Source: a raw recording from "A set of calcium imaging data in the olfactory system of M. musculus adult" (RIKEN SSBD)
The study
In vivo two-photon GCaMP imaging at several levels of the adult mouse olfactory system, comparing activity during nasal airflow (natural breathing, artificial sniffing or continuous flow) and during odors at several dilutions.

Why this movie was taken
It is one trial of a concentration series that includes benzaldehyde, valeraldehyde and blank trials. The odor, benzaldehyde 1:900, is inferred from the file label. The mouse is alive and tracheotomized, with artificial sniffing, one cycle per 0.6 s (inferred). GCaMP3 reports calcium in mitral/tufted cells (dendrites in glomeruli, inferred). Both panels show the same 509 x 24 µm strip, 0.66 µm per displayed pixel. Top: fluorescence in gray, fixed contrast, lightly smoothed. Bottom: dF/F against the mean of 48-53 s, 4 µm blur: black no change, red +30%, yellow +80%, white +150% or more, blue -25%, cyan -50%. There are 207 frames, 0.106 s apart, each the mean of 3 scans, covering 48.0-69.8 s of a 73 s recording. Stimulus times are not recorded; odor onset near 55 s is only inferred from other sampled trials. No airflow trace, no motion or bleaching correction; detector offset not subtracted. The narrow strip cuts through structures, and slow brightness drift or tissue movement can also colour the lower panel.

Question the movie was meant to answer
Does calcium signal in the strip change during the trial, and if so where, when, in which direction, and with any relation to the sniff cycle?

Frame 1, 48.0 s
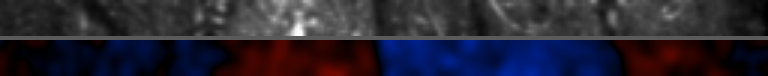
This strip crosses the input layer of a living mouse's olfactory bulb. In each glomerulus, axons of sensory neurons that share one odorant receptor excite the dendritic tufts of mitral and tufted cells, while periglomerular and short-axon cells shape that drive. GCaMP3, here probably in the mitral/tufted dendrites, brightens as calcium enters during synaptic input and spiking. Other work shows that airflow alone can activate sensory neurons, partly through mechanical sensitivity, so artificial sniffing can impose a rhythm on glomeruli without odor. The trial asks how benzaldehyde, probably arriving near 55 s, changes that activity.

The bulb is now in its presumed pre-odor state, but its glomeruli are not uniform. Patches of textured neuropil, roughly 100 µm wide and parted by darker gaps, are probably individual glomeruli. The brightest sits modestly above its own 48-53 s mean; across a dark boundary, the adjoining territory, perhaps two glomeruli, sits below its mean, and the next patch is again slightly above. Because the sign flips at anatomical borders, glomerulus-specific calcium, probably at different sniff phases, is more likely than uniform drift. One frame cannot establish a rhythm or exclude movement, and the high resting brightness may reflect GCaMP expression rather than activity.

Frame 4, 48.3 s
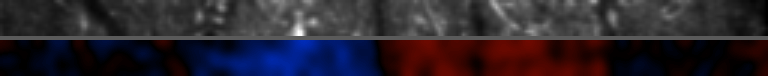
Neighbouring glomeruli are being driven out of step before the presumed odor onset. In 0.3 s, about half an inferred sniff cycle, the brightest glomerulus drops from modestly above its mean to below it, while the territory across the dark boundary does the reverse. That territory now looks like two glomeruli, as suspected: the one beside the boundary climbs first and is above its mean by 48.2 s, while its neighbour dips further at 48.1 s, then crosses about 0.1 s later. The next patch relaxes toward its mean.

Dendrites and dark gaps stay in place while the signal reverses within glomerular borders, so calcium change is favoured over tissue movement or drift. Airflow probably excites sensory neurons of each receptor type with a different delay, with local inhibition shifting the timing further. GCaMP3's slow kinetics likely blunt these swings. One reversal fits sniff locking, but repetition is needed to show it.

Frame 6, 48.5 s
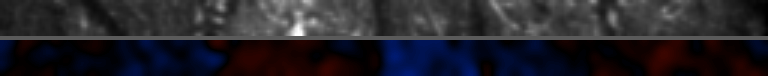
The glomeruli now swing back, completing nearly a full inferred sniff cycle in the same order. The glomerulus beside the boundary, which rose first, also falls first: it is near its mean at 48.4 s and clearly below it at 48.5 s. Its neighbour is still high at 48.4 s, then drops just below its mean, again about 0.1 s behind. The brightest glomerulus stays low until 48.4 s, then climbs above its mean within one frame, and the far patch turns upward with it.

This return about 0.5 s after the first frame strengthens the case for sniff locking. The abrupt rise probably reflects synchronous sensory input opening calcium channels in mitral/tufted dendrites; the falls would be calcium extrusion and buffering once drive stops, perhaps hastened by periglomerular inhibition. They are quick for GCaMP3, so a small contribution from rhythmic focus shifts remains possible, although opposite signs in adjacent glomeruli argue against a uniform one.

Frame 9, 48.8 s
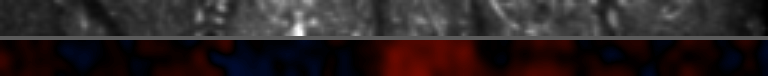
The glomeruli begin a second round in nearly the same order, which makes an airflow-imposed rhythm more likely. The brightest glomerulus peaks at 48.6-48.7 s with the far patch, then falls to slightly below its mean by 48.8 s. The glomerulus beside the boundary climbs out of its trough, crosses its mean at 48.7 s and becomes the strongest. Its neighbour sinks further until 48.7 s, then rises just above its mean within one frame. These crossings come 0.5-0.6 s after their earlier counterparts, close to one inferred sniff cycle.

Probably each receptor type's sensory neurons excite their mitral/tufted cells at a fixed delay within the cycle. However, a drop of about 10% in 0.1 s, nearly half of the whole swing, is brisk for GCaMP3, whose decay takes a few tenths of a second in other cells (PMC4630588). Opposite signs in neighbours do not settle the cause, because a rhythmic focus shift could dim one glomerulus while brightening another. Sideways movement at the pump rhythm is only a few hundredths of a micrometre, so calcium is the likelier source, with a focus contribution not excluded.

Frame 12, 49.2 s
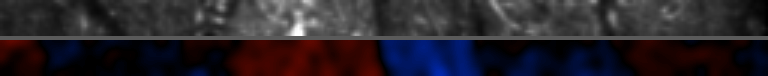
The glomeruli complete a second round, so the rhythm has now repeated before the presumed odor onset. The brightest glomerulus reaches its trough at 49.0 s, then jumps above its mean in one frame by 49.2 s, about 0.64 s after its previous upstroke and close to the inferred sniff period. The glomerulus beside the boundary again falls first, while its neighbour peaks at 49.0 s and drops slightly below its mean only at 49.2 s. The far patch dips and recovers with the brightest glomerulus, as if the two share a sniff phase.

Each glomerulus probably receives sensory drive at its own fixed delay after airflow. The boundary glomerulus takes about 0.3 s to decline from +10% to -10%, and its neighbour falls at a similar pace, from +13% to just below its mean in 0.2 s. Both declines are spread over several frames, which is easier to reconcile with calcium clearance and GCaMP3 unbinding than a single sudden step would be. Dendrites hold their lateral positions, but small rhythmic focus shifts remain possible, and without an airflow trace the sniff link stays inferred.

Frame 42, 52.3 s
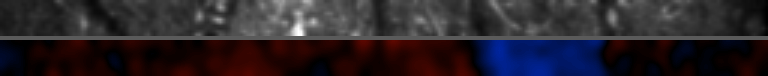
The glomeruli keep the same staggered rhythm about three seconds later, with swings of similar size and no sustained rise or fall. The brightest glomerulus is high at 51.6 and 52.2 s, close to one inferred sniff cycle apart, and the far patch weakly follows it. The glomerulus beside the boundary is high at 51.2 and 51.8 s, while its neighbour is high around 51.3-51.5 s and again at 51.9-52.0 s. This is a repeating sequence of phases rather than simple alternation. The dim territory on the brightest glomerulus's other side also rises at 51.2 s and faintly at 51.8 s, perhaps a weaker rhythm.

Stable timing probably reflects receptor-specific airflow sensitivity and delays, shaped by local circuits. Falls below the mean need not be inhibition, because that mean includes each cycle's peaks. Structures stay aligned, though a regular pump could also drive focus shifts. This gives a consistent rhythmic baseline before the presumed odor.

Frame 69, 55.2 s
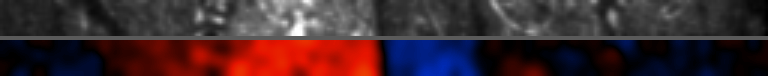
The brightest glomerulus has just fired a much larger calcium transient, the first departure from the steady rhythm and probably the first odor-driven sniff. Its two preceding peaks, at 54.0 and 54.6-54.7 s, were about +10%; after the usual trough, reaching -13% at 55.0 s, it is near its mean at 55.1 s, then reaches nearly +30% at 55.2 s. The rise comes about one inferred sniff cycle after the last peak, so the timing is roughly kept while the peak almost triples.

Benzaldehyde probably binds this glomerulus's receptor, adding to airflow drive so that sensory axons release more glutamate onto mitral/tufted dendrites. In the blank trial of this series the same glomerulus falls at this time and loses its rhythm, so stimulus switching alone does not explain the rise. The dim territory beside it rises weakly, from shared input, spread or out-of-focus light. The boundary glomerulus is low, as usual at this phase, so odor-evoked inhibition need not be invoked. Its neighbour stays near its mean, and the far patch fails to rise clearly. This selectivity argues against a general focus shift, but one frame cannot show whether the response persists.

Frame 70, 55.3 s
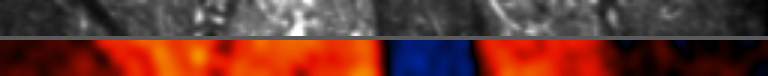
The odor response, if that is what this is, has spread within 0.1 s from one glomerulus to several, while others stay out. The brightest glomerulus climbs further, to about +40%. The dim territory beside it now matches that, so my suggestion of spread or out-of-focus light no longer suffices; it probably has its own input. The boundary glomerulus's neighbour jumps from near its mean to about +30%. In the baseline rhythm it rose after the boundary glomerulus and would be near its trough now, but it fires first, so odor probably advances its drive as well as strengthening it.

Benzaldehyde likely activates several receptor types, each recruiting its mitral/tufted dendrites at its own latency. The same dendrites brighten in place, favouring calcium entry over tissue movement. The boundary glomerulus sits about 10% below its mean between active territories. That is no lower than its ordinary trough in each airflow cycle, so it gives no sign yet of lateral inhibition: the glomerulus is simply not recruited. Its usual upstroke is due about now, so the next frames should help decide. The far patch and the tissue beyond the vessel-like gap barely change.

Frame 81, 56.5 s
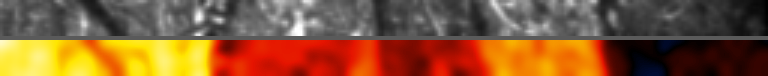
The odor response now builds over successive sniffs into a sustained, glomerulus-specific pattern. The dim territory beside the brightest glomerulus climbs in two steps, to about +60% by 55.5 s and +95% by 55.8 s, while most tissue beyond the dark, vessel-like gap stays near +20-25% through the first sniff and jumps to about +100% with the second, by 56.0-56.1 s; these are probably separate glomeruli with different latencies. Both stay high at 56.5 s, probably because each sniff adds calcium faster than it is cleared.

The boundary glomerulus is recruited only on the second sniff: it makes a small peak near +4% at 55.5 s, dips slightly, then reaches about +30% at 56.1 s and stays elevated. This rules out insensitivity; weaker or slower receptor drive, or early inhibition, could explain the delay. Its neighbour holds at about +55-75%.

The brightest glomerulus keeps swinging between about +15% and +40-50%, so the sniff rhythm persists beneath the odor drive. The far patch fires two clear transients of about +22%, at 55.5 and 56.1 s, well above its baseline swings and near the troughs of the brightest glomerulus, then returns near its mean by 56.5 s. It is therefore first excited, then rapidly adapts or loses its drive. Fixed structures and sharp borders favour calcium over movement.

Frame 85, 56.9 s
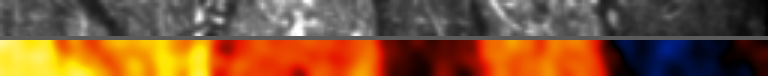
The odor-activated glomeruli now stay elevated while following the inferred sniff cycle at different phases. The brightest glomerulus falls from about +30% to nearly its mean at 56.7 s, begins to recover, then jumps to about +40% by 56.9 s. The boundary glomerulus does nearly the reverse, about +30% at 56.6-56.7 s and near +10% by the end. Its neighbour rises to about +67% with it and eases to about +50%.

The two strongest glomeruli also part: tissue beyond the vessel-like gap peaks near +125% at 56.7 s as the dim territory dips to about +60%, supporting separate inputs. Because the brightest glomerulus falls so quickly, slow GCaMP3 decay cannot by itself hold the plateaus up; prolonged receptor drive or persistent mitral/tufted firing is probably involved.

The far patch, excited only moments ago, slips about 5% below its mean, and no longer rises with the brightest glomerulus, its former partner. Lateral inhibition could do this, but in other bulb recordings suppressed mitral/tufted calcium nearly always came with reduced glutamate input (PMC8059884), so weaker sensory drive is at least as likely; a slight focus shift remains possible.

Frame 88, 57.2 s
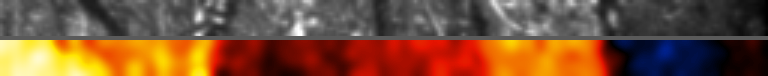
The odor-activated glomeruli pass into the opposite half of the inferred sniff cycle, so the rhythm still shapes their response while overall drive stays high. The brightest glomerulus holds near +40% until 57.0 s, then drops to about +10-15% by 57.2 s. The boundary glomerulus bottoms out near +10% and climbs to about +25%. Its neighbour dips to about +40% at 57.0 s and recovers to about +55%, rising with it. Tissue beyond the vessel-like gap strengthens to nearly +120%, while the territory between that gap and the brightest glomerulus peaks at 57.0 s and eases.

Each glomerulus's sensory axons probably deliver odor-driven glutamate at a different delay, with periglomerular inhibition perhaps cutting some responses short. The brightest glomerulus falls least on the side facing the boundary, perhaps from uneven dendritic input or a second glomerulus there.

The far patch stays about 5% low while the brightest glomerulus falls, so it no longer follows that glomerulus's phase; slower inhibition, weaker drive or drift remain possible.

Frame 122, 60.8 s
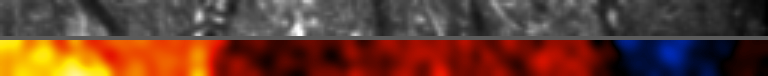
The odor response eases at different rates: some glomeruli lose much of their plateau while others keep firing with each inferred sniff. The boundary glomerulus's neighbour falls from about +55% to a swing of roughly +5-20%, and the boundary glomerulus now returns almost to its mean each cycle. Most tissue beyond the vessel-like gap drops from above +100% to about +50-75%, but the wedge at the vessel's edge holds near +70%, so it probably has a separate input. The brightest glomerulus still peaks near +35% at 60.0 and 60.6 s, which argues against general bleaching.

The declines are gradual and glomerulus-specific, which suits receptor desensitization or presynaptic inhibition of sensory axons; falling odor concentration is possible too, because odor offset is unmarked. The boundary pair dip together when the brightest glomerulus peaks; their former lag of about 0.1 s has shrunk to a few hundredths of a second.

The far patch stays about 5-10% low and its sniff rhythm has almost vanished while its neighbours still cycle. A pump-driven focus shift would not stop in one glomerulus alone, so that rhythm was probably neural. The patch has lost its airflow drive or is inhibited; the same reversal from early excitation to suppression appears in the weaker benzaldehyde trial but not in the blank.

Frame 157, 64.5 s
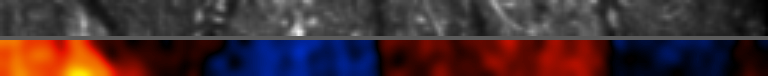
The odor drive ends abruptly near 61.2-61.5 s, and most glomeruli return to the airflow-like rhythm. Over that cycle the brightest glomerulus loses its +35% peaks, the territory between the vessel-like gap and it falls from about +55-65% to about +20% and then near its mean, and the far patch starts back toward its mean. The boundary glomerulus instead rebounds, to about +30% at 61.4 s and again near 62 s, before easing. Opposite changes at one moment fit odor withdrawal better than adaptation, and other trials of this series, blank included, also switch at about this time. The boundary's rebound is probably an off-response or release from inhibition.

The brightest glomerulus now swings from about 10-15% below its mean to 13% above, peaking at 63.6 and 64.2 s. The boundary glomerulus again turns down before its neighbour, by about 0.1 s, and the brightest has returned to its pre-odor phase, having peaked earlier in the cycle during odor. This suggests that odor added to and advanced an airflow rhythm without resetting it.

Tissue beyond the gap still holds near +30-50%, which strengthens the case for separate glomeruli; other work reports glutamate input that outlasts some odors (PMC8059884), so prolonged sensory drive, lingering odor or persistent mitral/tufted firing could explain it. The far patch again rises with the brightest glomerulus, crossing its mean by 64.2 s; this recovery makes reduced drive or inhibition more likely than drift.

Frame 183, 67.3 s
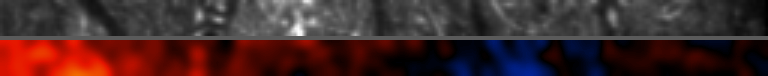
Most of the strip has returned to its airflow-like rhythm, while one site keeps a raised calcium level. The brightest glomerulus swings within about ±14% of its mean, with upstrokes by 66.5 s and again by 67.2 s, about one inferred sniff cycle apart. The boundary glomerulus again leads its neighbour by roughly 0.1 s: it is already below its mean at 66.4 s while the neighbour is still partly elevated, and it recovers first at 67.3 s. The same receptor-specific delays and local circuits probably set this order before and after odor.

The far patch rises and falls by about 5% around its mean with the brightest glomerulus, so its reduction has lifted, further favouring odor-linked inhibition or reduced drive.

Tissue beyond the vessel-like gap still cycles at about +30-45%, peaking when the brightest glomerulus is low. At matching phases it has declined only slightly since 64.5 s. That is too persistent for GCaMP3 decay alone, so lingering odor, continued sensory drive or persistent mitral/tufted firing is likely, though a local baseline shift could contribute.

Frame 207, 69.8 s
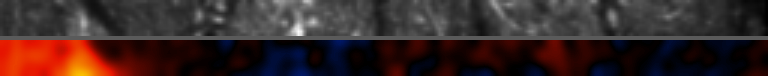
The strip stays in its airflow-like rhythm to the end, while the tissue beyond the vessel-like gap holds a raised calcium level instead of recovering. The brightest glomerulus turns up again by 69.0 and 69.5 s, about one inferred sniff cycle apart, and the far patch follows weakly. The boundary glomerulus still falls first, below its mean at 68.8 s while its neighbour remains about 7% high.

Beyond the gap, most tissue swings between about +25 and +40% and declines only slowly, and it keeps a sniff rhythm several times larger than its faint pre-odor one. The wedge at the vessel-like edge is higher, averaging about +55% in its brightest part and touching +80% at its core when the brightest glomerulus is low. Those peaks fluctuate by a few percent from cycle to cycle without a clear climb over this stretch. The site therefore stays depolarised or driven, rather than being re-excited late: its receptors probably still meet lingering benzaldehyde, or its mitral/tufted cells keep firing. A plateau does not show which.

Overall, the probable odor reshaped a pre-existing rhythm glomerulus by glomerulus; most drive faded, but this site did not recover by the end.

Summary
In each glomerulus, sensory axons sharing one receptor excite mitral/tufted dendrites, whose calcium GCaMP3 reports. Before odor (48-55 s), airflow probably drove neighbouring glomeruli by about ±5-15% at different delays: the brightest alternated with the boundary glomerulus, which led its neighbour by about 0.1 s, repeating every 0.60 s. At 55.2-55.3 s, probably the first odor sniff, several glomeruli rose together; the boundary glomerulus joined on the second sniff, near 56 s. Tissue beyond the vessel-like gap paused near +20-25%, then exceeded +100% from about 56.1 s. The far patch fired twice (+22%, 55.5 and 56.1 s), then sank 5-10% and nearly lost its rhythm. After gradual, unequal declines, drive broke off near 61.2-61.5 s: the brightest glomerulus and the dim territory beside it fell, the far patch began recovering and the boundary glomerulus rebounded to +30%. By 64.5 s most glomeruli had resumed their earlier rhythm, while tissue beyond the gap held a plateau, about +40% easing to +30%, with its vessel-side wedge near +50-55%.

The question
Yes, calcium signal changes, glomerulus by glomerulus. It rises from 55.2-55.3 s in most glomeruli, strongest beyond the gap (about +125% at 56.7 s); the far patch is excited, then falls from 56.9 to 61 s and recovers by 64-65 s. A 0.60 s rhythm precedes, modulates and outlasts the response. During odor the brightest glomerulus peaks about 0.07 s earlier in the cycle and the neighbour about 0.09 s earlier; the brightest returns fully and the neighbour only partly. Structures hold position, and the far patch's rhythm stops while others continue, so pump-driven movement is an unlikely source of it. Without an airflow trace, sniff locking remains inferred.

The blank trial is not flat: over the same 55-61 s the brightest glomerulus falls by about 30% and loses its rhythm, the far patch rises, and both change back near 61 s. Switching the air stream therefore has effects of its own, and part of the baseline rhythm may reflect trace odor in that stream. Against that blank, the rises in the brightest glomerulus, the dim territory and beyond the gap are best explained by benzaldehyde; the far patch's early rise is less certain. The break near 61.3 s, shared across trials, points to stimulus withdrawal, and the decline before it probably includes adaptation.

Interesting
1. The site beyond the gap has little baseline rhythm, yet responds most and stays raised for at least 8 s after offset. It returns to baseline after valeraldehyde 1:2700 and in the blank, and stays partly raised after each benzaldehyde dilution sampled, so lingering odor or prolonged benzaldehyde-driven firing is likelier than baseline drift. Longer recordings and presynaptic imaging of sensory axons would separate these.

2. The boundary glomerulus is recruited one sniff late. Before that it sits no lower than its ordinary trough, so early inhibition is not shown; weaker or slower receptor drive is the simpler reading. The delay recurs at 1:300 and 1:2700, which raises confidence. Local GABA-receptor block would test for inhibition.

3. The neighbour normally follows the boundary glomerulus but fires before it at odor onset, then nearly with it, and afterward lags again by about 0.1 s. Odor probably advances its sensory drive, so timing could carry odor information. Confidence is moderate. Faster imaging with recorded airflow, varied sniff rate and a calcium-insensitive reference dye would test it.

